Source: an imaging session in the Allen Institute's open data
# In a running mouse, each familiar picture holds VIP interneurons at a different level

VIP interneurons in visual cortex are often described as carriers of general news: the animal is running, or something unexpected has happened. In this mouse they also carried specific news. As one familiar photograph flashed again and again, each cell settled over about four seconds at a level of activity that depended on the photograph. From 87 cells, in a single blank gap between flashes, the repeated picture could be named 85% of the time out of eight possibilities. Yet most of these cells were suppressed by the flashes, and were more active when the screen stayed blank. They seem to represent a picture largely by how far it holds them down, most clearly in primary visual cortex.

The mouse was distinctive too. With no task and no reward, it ran for 98% of the hour and covered about 1.07 km. That exposed a second surprise: outside primary visual cortex, VIP cells were more active at moderate speeds than during the animal's fastest running.

## The circuit and the experiment

VIP cells, named for the vasoactive intestinal peptide they make, are inhibitory neurons concentrated in the upper layers of cortex. Other work has established that they mainly inhibit somatostatin interneurons, which inhibit pyramidal cells and also inhibit VIP cells in return. Active VIP cells therefore tend to lift a brake on the local network. They become more active with locomotion (Pakan et al., 2016, eLife). They favour weak stimuli and are suppressed by strong ones, the reverse of somatostatin cells (Millman et al., 2020, eLife). In trained mice they are suppressed by familiar images and ramp up between them (Garrett et al., 2020, eLife).

This Allen Institute session comes from a 201-day-old female trained to lick when a flashed picture changed. She had seen the same eight pictures in 47 earlier sessions, but this was her first passive viewing, with the water spout withdrawn. For an hour a picture appeared for 250 ms every 750 ms, with grey in between. Each picture typically ran for 11 flashes before another replaced it. There were 359 changes and 197 omitted flashes; she had met omissions in only one earlier session. Five minutes of grey screen came before and after, and ten showings of a 30-second film closed the session.

Two-photon imaging of the calcium indicator GCaMP6f followed four areas at once, about 11 times a second. There were 30 cells in primary visual cortex (V1) and 21, 16 and 20 in the lateromedial (LM), anterolateral (AL) and anteromedial (AM) areas. Most lay 175–189 µm deep, and eleven lay at 279–295 µm. Activity below is fluorescence as a percentage above each cell's quiet baseline, and differences are given in percentage points. A trace of screen light reached the microscope, which confirmed stimulus timing to about 20 ms and was subtracted.

## Each picture sets a level

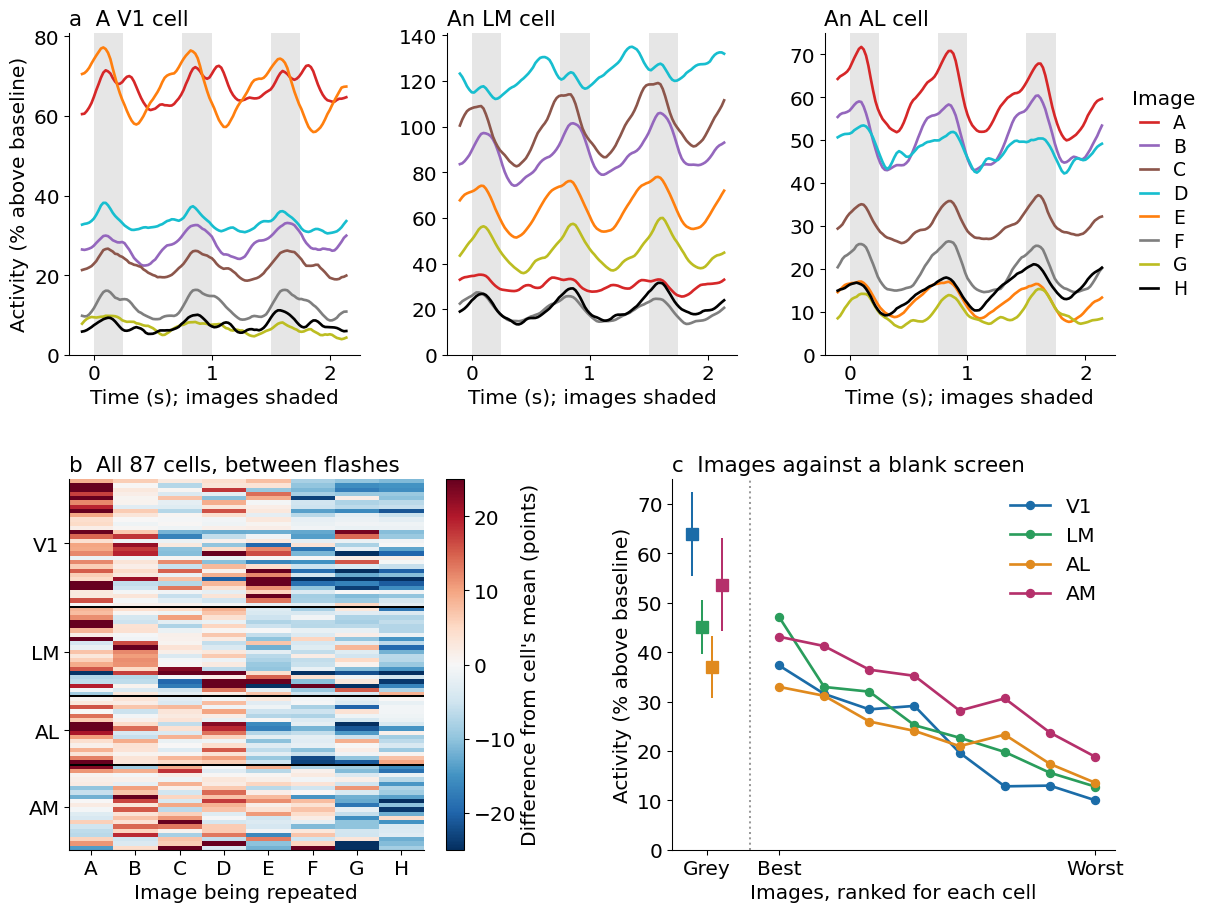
The expected rhythm was present. Activity peaked 0.10 s after each picture appeared, fell to a trough at 0.42 s and climbed again through the grey. Of the 87 cells, 65 fell significantly after a flash and 59 climbed late in the gap. Only eight rose after a flash, most of them in V1.

This rhythm was a ripple of about 6 points on something much larger (panel a shows three clear examples). Between flashes, cells averaged 42% during runs of their best picture and 13% during runs of their worst, with best and worst chosen from separate stretches of the session. The picture mattered significantly to 86 of the 87 cells. Its identity predicted about five times as much of a typical cell's moment-to-moment variance as omissions and changes added, 6.6% against 1.3%.

The cells partly agreed about the pictures (panel b). One picture, labelled A, was best for 36 cells, and another, H, was worst for 35. But they disagreed enough to form a code. Their pattern 200–470 ms after a repeated picture had vanished identified it in 85% of held-out gaps, or 80% counting gaps just after a change, where chance is 12.5%. The pattern from the first 18 minutes still identified 69% of pictures in the last 18. The code lay mainly in the slow level, since discrete calcium events identified only 27%.

Behaviour does not explain this. Mean running speed differed by only 2–3 cm/s among pictures. Running, pupil, eye position and brain motion together identified at most a quarter of pictures, and the cells still identified 82% once those influences were discounted. Accuracy was also 82% without the signal common to each field of view, and 84% with all surrounding background fluorescence subtracted.

Calcium outlasts spikes, so a picture's trace in the gap need not be a memory. It was not purely a fading remnant, however. Fluorescence rose during the late gap, by 3–4 points after a cell's best picture and 2–3 after its worst, whereas a remnant would have fallen fastest after the best.

## The levels are mostly degrees of suppression

Most pictures left the cells less active than no picture did (panel c above). During the last 15 minutes of flashes the cells averaged 27%. On the steady grey screen that followed they averaged 52%, although the mouse ran at the same 30 cm/s and its pupil was slightly smaller. Bleaching would have pushed the other way. Grey beat the flashes in 75 cells, beat the worst picture in 84, and beat even the best picture in 57.

V1 was held down hardest. Its cells reached 64% on grey, 37% with their best picture and 10% with their worst. In LM and AL the best picture roughly matched grey, so it amounted to an escape from suppression. The comparison rests on the closing grey period, during which activity declined to about 45%; by its end, grey beat the best picture in only about half the cells. When the flashes first began, only V1 fell within the first minute, from 61% to 40%, although the mouse's slowing may have masked a fall elsewhere.

The probable mechanism is steady excitation, sustained by running, set against inhibition that depends on the picture. Somatostatin cells are the obvious source of that inhibition. A picture with strong contrast in the part of the visual field served by a patch of cortex would recruit them well and push nearby VIP cells down. Consistent with a local cause, picture preferences were more alike within an area than between areas (mean correlation 0.42 against 0.29). Somatostatin cells were not recorded, and picture-dependent excitation could contribute too, as could brightness, since grey cast more light than the pictures.

## A change resets the level, and repetition rebuilds it

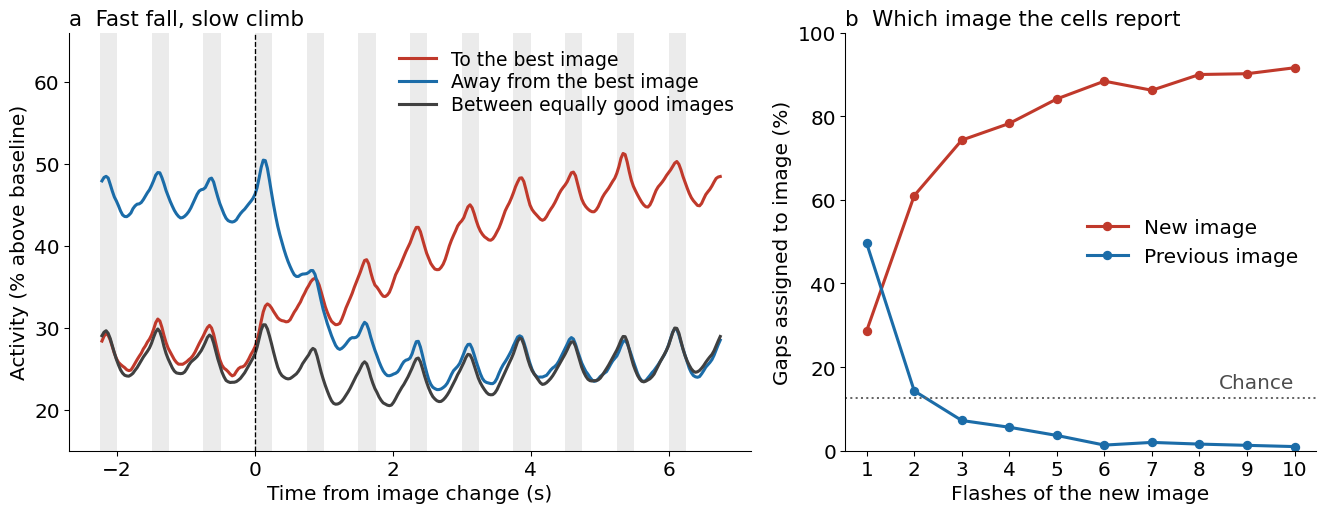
Many visual neurons respond most to the first presentation and then adapt. The VIP level ran the other way (panel a). When a cell's best picture arrived, activity climbed from about 27% to 47%, reaching halfway at the third flash and nine-tenths at about the sixth. When the best picture was replaced, about three-quarters of the fall was complete by the second flash and nearly all by the third.

The population therefore lagged behind the screen (panel b). In the gap after the first flash of a new picture, it indicated the previous picture more often than the new one, 50% against 29%. The new picture reached 61% after two flashes and 88% after six.

The change itself had two effects. First came a brief excess of 3–4 points, peaking at 0.2 s and significant in 35 cells. Then, from one to three seconds after the change, activity sat about 4 points below its earlier level. This dip was significant in 35 cells, while one cell moved the other way. It was at least as deep when the mouse did not slow down.

A slow, nonlinear indicator could exaggerate the climb and probably accounts for much of the one-flash lag. It does not readily explain why cells also dipped, by 3 points, when the change was between two pictures that held them at nearly the same level. That dip appeared in 73 of the 87 cells. Something specific to the repeated picture seems to accumulate and then be lost at the change.

VIP cells are known to grow more active over seconds of a sustained stimulus, while most somatostatin cells weaken (Heintz et al., 2022, Nature Communications). A plausible reading is that the inhibition recruited by one picture tires with repetition, and a new picture recruits fresh inputs that restore it. If so, VIP cells would gradually return gain to a cortex that keeps seeing the same thing. That function is a guess.

## An omitted flash lets the ramp run on

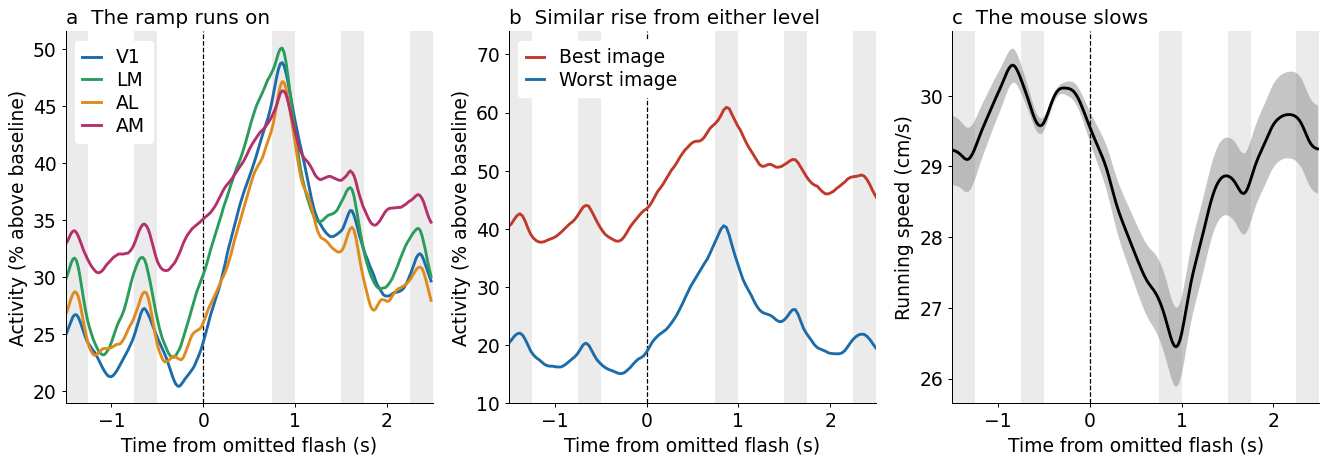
When a flash was left out, 66 cells rose significantly (panel a). Three fell, all of them among the few that pictures excite. The mean rise was 20 points in V1, 19 in LM, 16 in AL and 9 in AM. It did not wear off with experience, averaging 13 points in the first quarter of the omissions and 17–18 in each later quarter.

The rise looked more like continued release than a separate alarm. Activity was already climbing at 16 points per second before the picture was due. It continued at 20–24 points per second, with no jump, and was still rising at about 48% when the next picture cut it off. Cells that gained more from steady grey tended to gain more from omissions (rank correlation 0.49). Electrical recordings in this task likewise show visual cortical firing ramping straight through omissions (Nitzan and Buzsáki, 2025, Science Advances). The ramp was straight in LM, but it steepened from 15 to 28 points per second in V1 and from 14 to 24 in AL. That leaves room for a contribution from expectation, and with only one flash rhythm the two accounts cannot be fully separated.

The ramp was added on top of the picture's level (panel b). Cells rose 15 points after their best picture and 17 after their worst, peaking near 60% and 40%, so they had not converged on one blank-screen level. At the end of an omission, about a second after anything had been shown, the population still identified the last picture 52% of the time. Earlier work on this task reported that VIP omission activity carries no information about the preceding picture (discussed in Najafi et al., 2025, iScience). The difference may lie in what is measured. Here, too, discrete calcium events identified only 12–17% of pictures during omissions. The information resides in the slow level, and lingering calcium could supply some or all of it. It is not evidence that the cells predict the missing picture.

The mouse reacted to omissions, slowing by 2.9 cm/s (panel c), whereas the changes it had been trained to report barely altered its speed. Slowing did not cause the ramp, which was as large on the 66 omissions without slowing as on the rest (17 against 16 points).

## Beyond V1, activity peaks at moderate speed

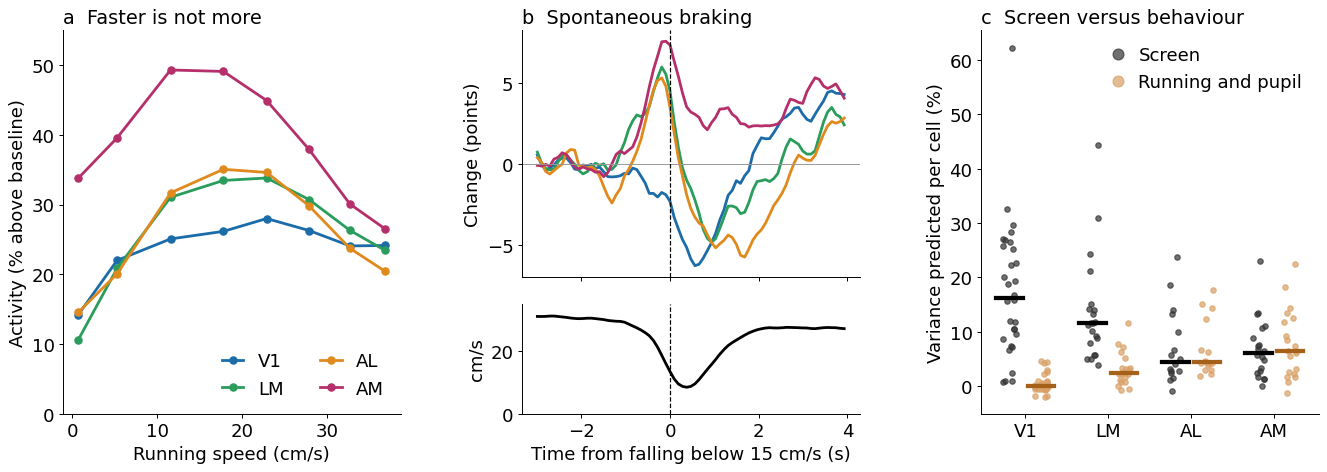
The mouse's median speed was 32 cm/s, and it stood still for only about 22 seconds of the hour. In those few seconds VIP cells in V1, LM and AL were at their quietest, 11–15%, as the usual link with locomotion predicts, while AM stayed at 34%. But more speed did not keep bringing more activity (panel a). Between moderate running (10–25 cm/s) and fast running (above 35 cm/s), activity fell from 33% to 23% in LM, from 34% to 20% in AL and from 47% to 27% in AM. V1 barely moved, from 27% to 24%. Of the 57 cells in the higher areas, 40 were significantly more active at moderate speed, compared with 6 of 30 in V1.

The areas also parted during 94 spontaneous slowdowns that occurred away from omissions (panel b). As the mouse braked, activity rose by 4–7 points in LM, AL and AM, while V1 slipped by 2. About a second later LM and AL had joined V1 below their starting levels, but AM had not. The burst was modest and reached significance in only about ten individual cells, all outside V1. It survived allowance for what was on the screen. Sideways brain motion, the only kind measured, accounted for little of the relation with speed.

The balance between screen and behaviour shifted across the areas (panel c). In the median V1 cell, the screen predicted 16% of the variance in held-out activity, and running and pupil predicted none. The corresponding figures were about 12% and 2% in LM, 4% each in AL, and 6% each in AM. Behaviour was the better predictor for 19 of the 36 cells in AL and AM, and for no cell in V1. Since the mouse almost never stopped, this describes variation within running.

Arousal probably supplies part of the explanation. In this mouse the pupil widened when running slowed (correlation −0.38), so speed and pupil size, which usually rise together, pulled apart. The cells sided with the pupil: 49 were more active when it was wide, and none was less active. Allowing for pupil size removed only a quarter to two-fifths of the speed effect in the higher areas, however. One guess is that steady running had become automatic, and that interruptions marked moments of orienting, which reach higher areas through neuromodulatory or motor inputs. With only one location sampled per area, differences in visual field position could also pass for differences between areas.

## Broad tuning and rare bursts

The picture code was dense. On a sparseness scale where 0 means equal activity for all pictures and 1 means activity for only one, the median cell scored 0.13, background activity included, and the highest about 0.5. The most reliable cell was an exception in kind, and its irregular outline may not be a cell body. Lying deep in V1, it responded sharply to three pictures, ignored the rest and fell during omissions. Without it the population still identified 82% of pictures.

No cell was indifferent to everything shown. Only one had no detectable response to flashes, picture identity or omissions, and it followed the film. In all, 83 cells repeated their time course across the first seven showings of the film. Cells are found by their activity, so truly silent VIP cells would have been missed.

Large calcium transients, standing at least six times the noise above their surroundings, were infrequent. The median cell produced 1.7 per minute, with most cells between 0.3 and 4.3. A typical transient lasted 1.1 s at half height, and no more than a tenth lasted over 3 s. They probably reflect bursts of spikes. The 1.25 s after omissions took up 7% of the time but held 19% of the transients. A typical one coincided with transients in three other cells, against one expected by chance.

A single omission was much clearer in the population than in any typical cell. It usually pushed only 21% of cells beyond their ordinary range, where 5% is chance, which is just what a modest, widely shared rise would give against each cell's own fluctuations. The population average left its ordinary range on 72% of omissions. Two of the 197, 98 seconds apart, stood out: activity leapt in all four areas, recruiting two-thirds of the cells and rising over five times as far as usual. Both came within five seconds of the mouse nearly stopping, though other omissions after such pauses were far smaller. A shared input, perhaps tied to arousal, may occasionally ignite the cells together.

## An unexplained surge in the last minute

The film did not simply suppress the cells. They averaged 73% during its first showing, more than on grey, and then settled within a minute to about half that. Over the first seven showings, grey beat the film in only 52 cells.

About 77 seconds before the recording ended, shortly after a blink, the population changed abruptly. Mean activity went from 36% to 65%, rising in 75 cells, and stayed high. The cells largely stopped following the film. The median cell's correlation with its usual film response fell from about 0.55 to 0.07 and 0.19 in the last two showings. The mouse changed too. Its running became halting, falling from 33 to 23 cm/s on average, and its eye opened wider. The pupil appeared about 30% narrower, although it could be tracked less than half the time.

The pattern of activity across cells now resembled their pattern on the blank grey screen (correlation 0.86) more than their pattern earlier in the same film (0.62), though 69 cells overshot their grey level. The cause was not recorded. One guess is that something degraded the mouse's view, such as fluid over the eye, releasing the cells from visual inhibition while also arousing the animal. A single uncontrolled event cannot separate the two, and both what the mouse saw and the state it was in moved these cells throughout the session.

